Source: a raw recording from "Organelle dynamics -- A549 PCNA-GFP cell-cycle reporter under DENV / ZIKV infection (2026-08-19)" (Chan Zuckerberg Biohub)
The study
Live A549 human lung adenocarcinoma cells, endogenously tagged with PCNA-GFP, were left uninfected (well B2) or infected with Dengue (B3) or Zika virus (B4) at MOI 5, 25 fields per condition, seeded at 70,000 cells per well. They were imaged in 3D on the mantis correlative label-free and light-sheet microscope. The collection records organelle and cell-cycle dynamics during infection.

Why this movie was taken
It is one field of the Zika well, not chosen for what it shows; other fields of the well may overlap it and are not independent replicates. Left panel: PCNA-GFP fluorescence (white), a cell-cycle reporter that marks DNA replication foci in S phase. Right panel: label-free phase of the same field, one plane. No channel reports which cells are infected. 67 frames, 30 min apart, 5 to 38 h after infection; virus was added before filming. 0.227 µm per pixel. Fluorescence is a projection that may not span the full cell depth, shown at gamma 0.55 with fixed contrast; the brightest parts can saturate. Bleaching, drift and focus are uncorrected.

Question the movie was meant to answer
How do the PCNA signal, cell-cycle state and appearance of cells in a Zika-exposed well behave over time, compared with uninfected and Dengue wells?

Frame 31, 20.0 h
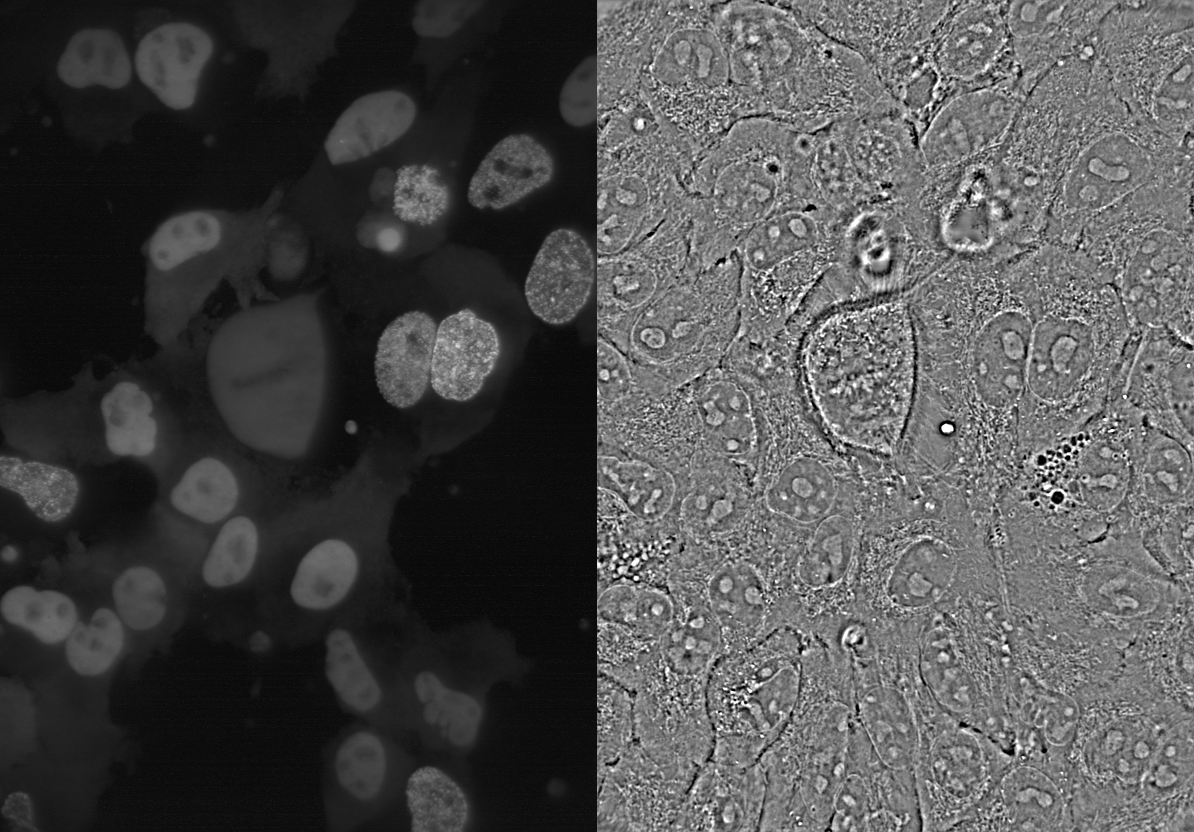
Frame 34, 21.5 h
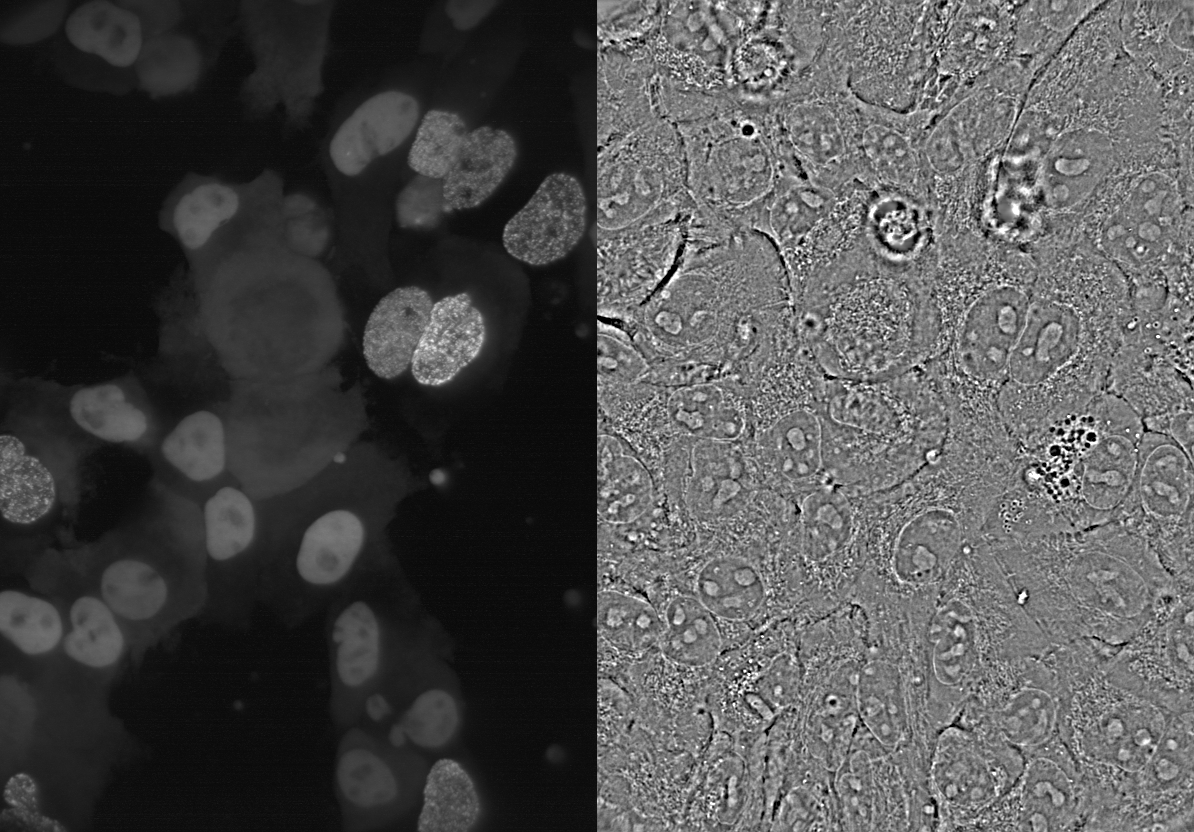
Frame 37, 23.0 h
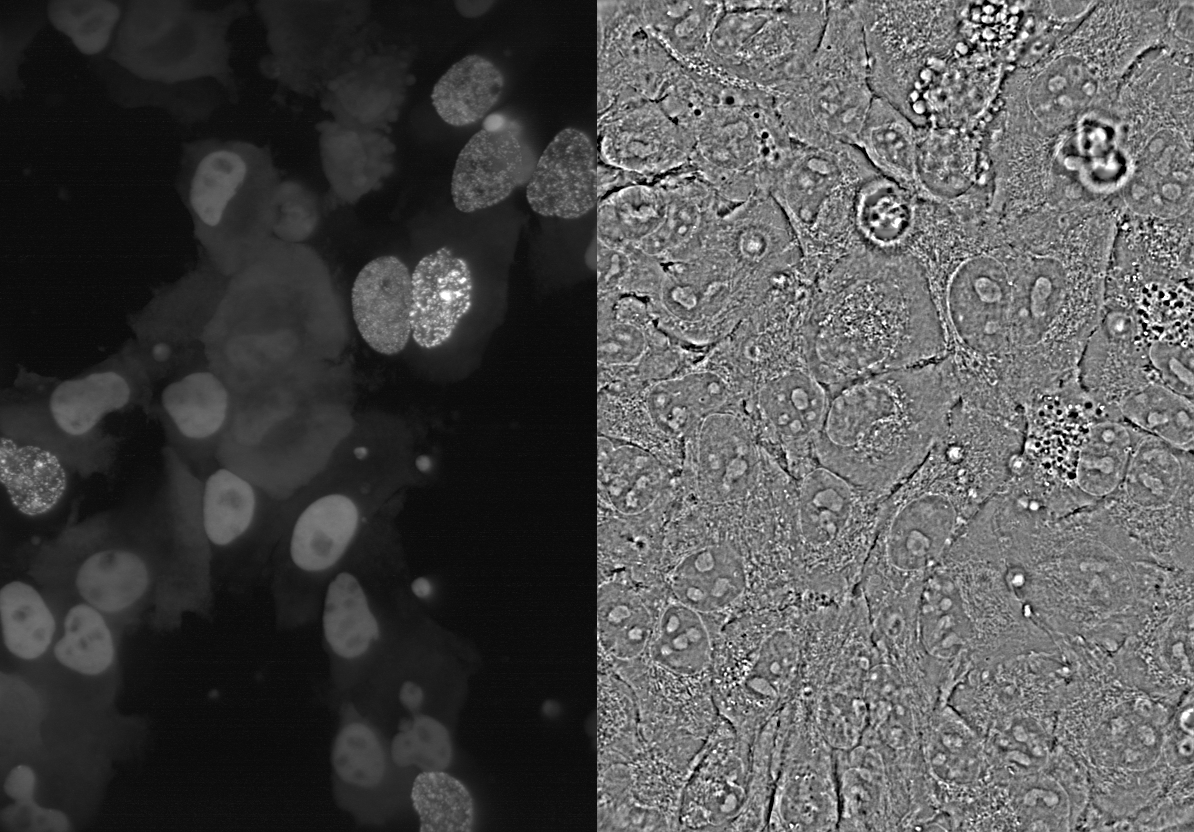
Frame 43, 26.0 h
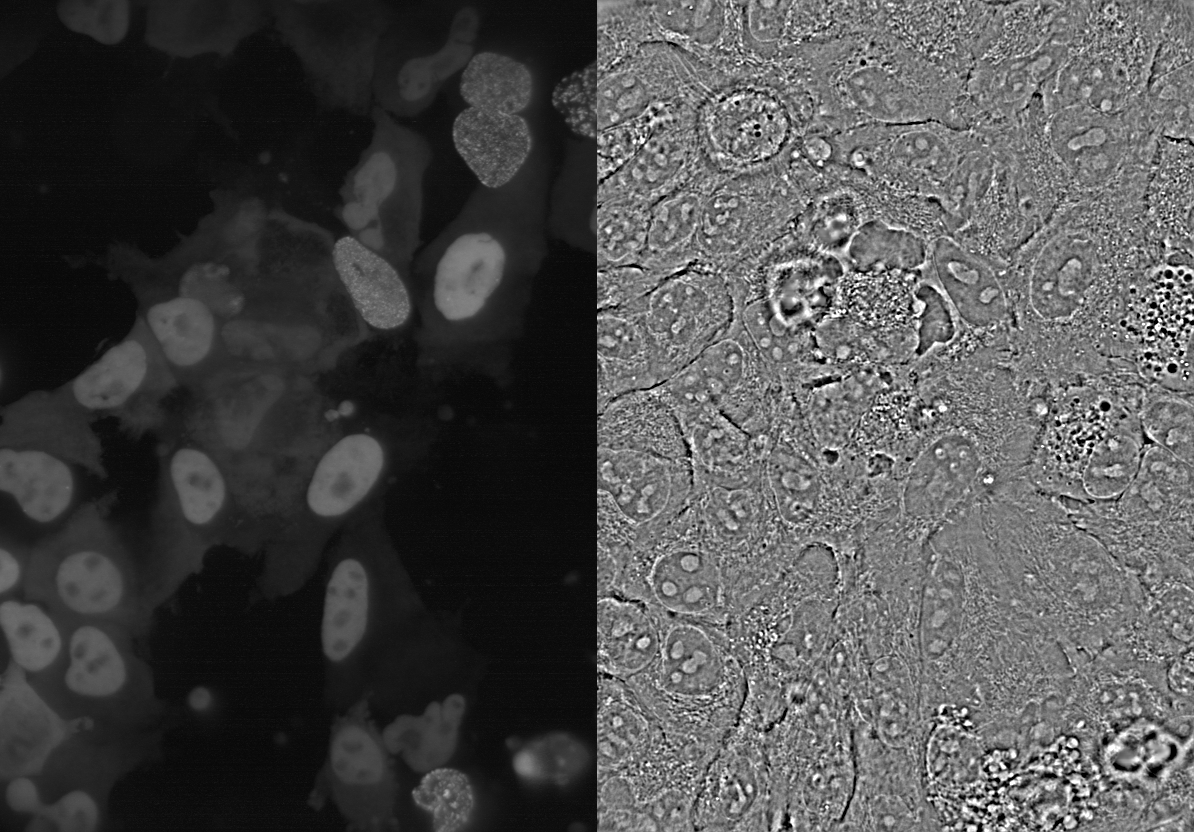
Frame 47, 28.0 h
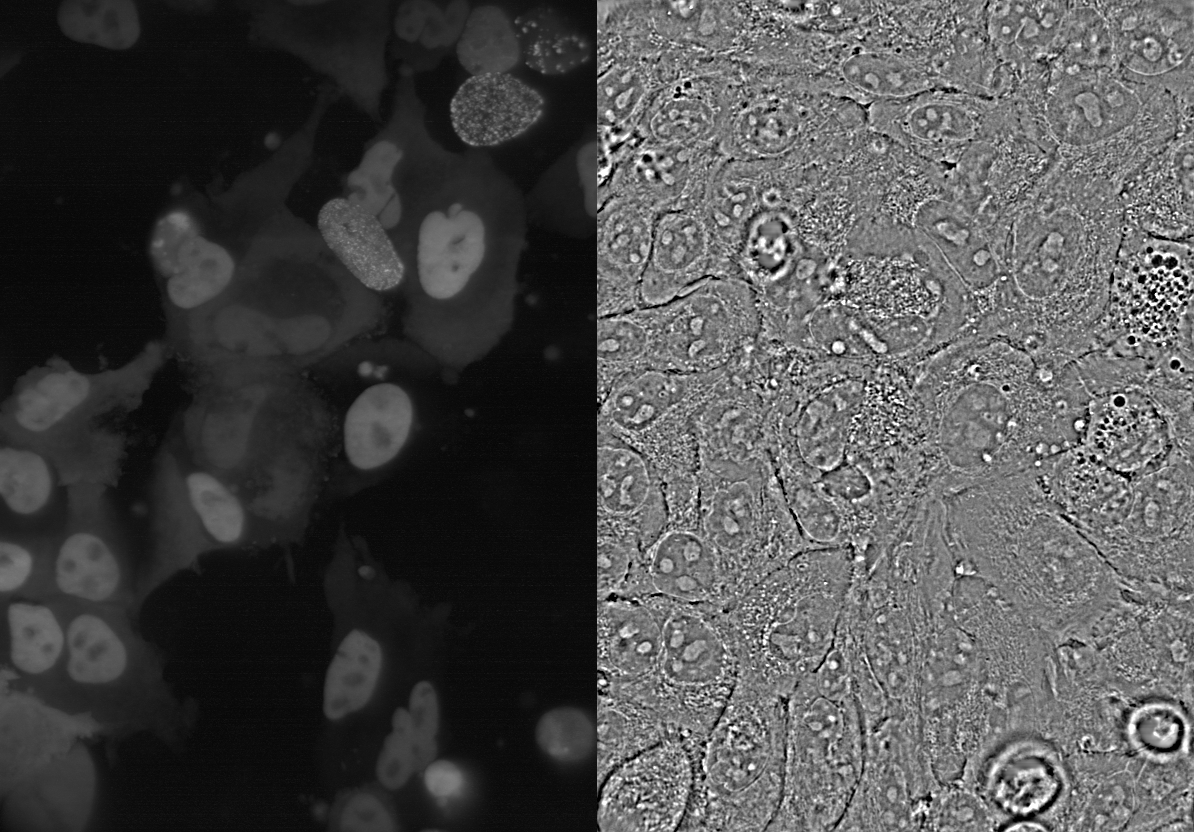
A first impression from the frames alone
Mitosis seems to expose a nuclear PCNA import or retention defect that interphase neighbours do not show. Frames: daughters born at about 10.5, 18 and 23 h regain PCNA-rich nuclei in roughly 0.5-1.5 h. The central sisters never regain strong nuclear PCNA in the 13-15 h before they die. The 29 h daughter's nucleus, re-formed in phase, stays darker than its cytoplasm until about 33.5 h. Adjacent interphase nuclei remain PCNA-rich throughout. Established: envelope breakdown mixes nuclear and cytoplasmic proteins, so each division forces the cell to refill its nucleus; flavivirus proteases have been reported to damage nucleoporins. Inference: an infected cell with weakened import could look normal until it divides, so post-mitotic refilling would be a sensitive single-cell readout of transport damage. Recovery does not slow steadily with time (daughters of a division near 35 h show nuclei again by 36.5 h), which suggests a cell-specific cause such as infection status. Loss of PCNA binding partners, reduced PCNA supply, a leaky envelope or cell thickness could also explain it.

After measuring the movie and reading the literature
Slow PCNA nuclear refilling after some divisions
After dividing, some cells in the Zika well left the replication protein PCNA in their cytoplasm for hours, but some cells in an uninfected well did the same, so the delay does not show viral damage; only one Zika-well daughter clearly stayed short of PCNA in its nucleus for longer than any uninfected cell measured.

The decisive tests, an infection stain, a second nuclear cargo and 3D ratios for every division, cannot be run on these movies. The one control that can be run, uninfected divisions, came out against the idea.

When a cell divides, its nuclear envelope breaks down, PCNA floods the cytoplasm, and each daughter must pull it back. The first reader saw daughters in a Zika-exposed field that seemed unable to, and proposed that division exposes viral damage to nuclear transport.

The slow cells are real. In the 29 h division the lower daughter's nucleus, outlined in phase, has about 0.57 times the cytoplasmic signal at 1.5-2.5 h, nears parity at 4.5 h and reaches only 1.0-1.3 by 8.5 h. Its sister is lower, 0.36 at 3.5 h and 0.8-0.9 at 8.5 h. The central sisters rebuild weakly enriched nuclei; much of their darkness is a granular juxtanuclear zone that excludes PCNA. It resembles a published Zika viroplasm (PMC8699624), but infection was not measured.

Uninfected cells do the same. In one of two uninfected movies, a daughter born at frame 51 keeps a nucleus darker than its cytoplasm for hours and its sister hovers near 1; both gain clear enrichment only after 7-8 h. Another uninfected pair is still weak after 5 h. Slow uninfected refilling was named in advance as a refutation. The reader's fast baseline is also too simple: one early daughter in the main movie needed over 3 h.

Does the Zika well show a longer stall? With single patches it seemed so. Comparing each nucleus with its whole surroundings, slow uninfected daughters reach 1.4-1.5 at 8 h, and the four late Zika-well daughters 1.9, 1.8, 1.3 and 0.9. One of four is clearly lower. Two facts still favour a difference: the 29 h pair dips deeper early, and the dark zone inflates the sisters' ratios. Two weaken it: the cells were picked by eye, and the projection mixes nucleus with cytoplasm above and below. A second Zika field has a similar pair in an unmeasurable pile; another Zika field and the Dengue field gave no clear case.

No paper accompanies the data. Zika is reported to deplete nucleoporins (PMC7354628), and PCNA is normally low after mitosis (PMC5464964). The best account is ordinary variation in reloading; a viral effect is untested and now rests on one division.

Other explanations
1) Virus-caused import or retention defect exposed by mitosis. For: the persistent low upper 29 h daughter and deeper early dip; mothers normal before division; published Zika effects on nucleoporins. Against: the same multi-hour delay without virus; 3 of 4 candidate daughters in or near the uninfected range at 8 h by ring; no infection marker or second cargo. About 8%.

2) Projection and thickness as the sole cause: cytoplasm above and below a small nucleus dilutes N/C. For: slow cells are freshly rounded or crowded. Against: simple dilution should not give 0.36-0.57. About 10%; contributes to all ratios.

3) Dying cell, leaky envelope or abnormal giant mother. For: the central sisters came from a giant nucleus and died about 13 h later. Against: a giant uninfected cell reloaded promptly (2.2-2.9 at 0.5-2 h). About 8%.

4) Low early-G1 PCNA or few binding partners. Published low for 8-10 h after mitosis; lowers the amount but does not alone make a nucleus darker than its cytoplasm. About 4% alone.

5) PCNA-excluding juxtanuclear zone read as an empty nucleus: true for much of the dark area in the central sisters, not for the 29 h nuclei seen in phase. A milder zone also exists uninfected (nucleus 126, zone 83, cytoplasm 95).

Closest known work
Nearest, opened in selected passages: PMC7354628. Zika and Dengue alter nucleoporins (Zika: TPR, Nup153, Nup98 reduced at 24 h), NS2B3 implicated. Same: a plausible basis for a transport defect at similar times. Differs: fixed cells and blots; the passages read do not concern PCNA or reloading after division.

PMC5464964 (opened, selected passages): endogenous mRuby-PCNA spreads to the cytoplasm at envelope breakdown, and nuclear expression stays low for 8-10 h after mitosis. Same: reporter behaviour in normal cells. Differs: population curve; the passages read do not describe daughters with nuclei darker than cytoplasm for hours.

PMC8699624 (opened, selected passages): Zika packs ER into a toroidal juxtanuclear viroplasm with a distorted nucleus; few mitotic cells, normal spindles. Same: a similar-looking body in the central sisters. Differs: no PCNA.

PMC10754076 and PMC13392929: abstracts only.

Left as new: only that individual A549 daughters, uninfected included, can take over 5 h to re-enrich nuclear PCNA. I did not find that printed; it is a modest extension of known reporter behaviour.

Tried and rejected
My own earlier claim that uninfected slow daughters recover by 8 h while four Zika-well daughters do not: it rested on single patches in the last frame. The ring test gave overlapping values for 3 of 4, so it is withdrawn.

Saturation and display gamma as the cause: ratios are within-frame after inverting gamma. Bleaching cancels in a ratio; focus and thickness do not, and projection could have produced part of the effect.

The 0.5-1.5 h baseline as a general rule: rejected. Interphase neighbours as a control: uninformative, as they never lost their PCNA.

Discarded: misplaced patches for the 11.5 h lower daughter at +4 to +6.5 h (redone); cytoplasm discs outside the cell (ratios above 10), Dengue ratios after +2 h in a check, and one off-target point in the giant uninfected cell (+3 h, 0.77). Ring sector ranges are wide (for example 0.5-2.6 in the lower sister at +11 h) where neighbours or empty areas fall in the ring.

Searches for PCNA reloading after division under flavivirus infection gave nothing closer.

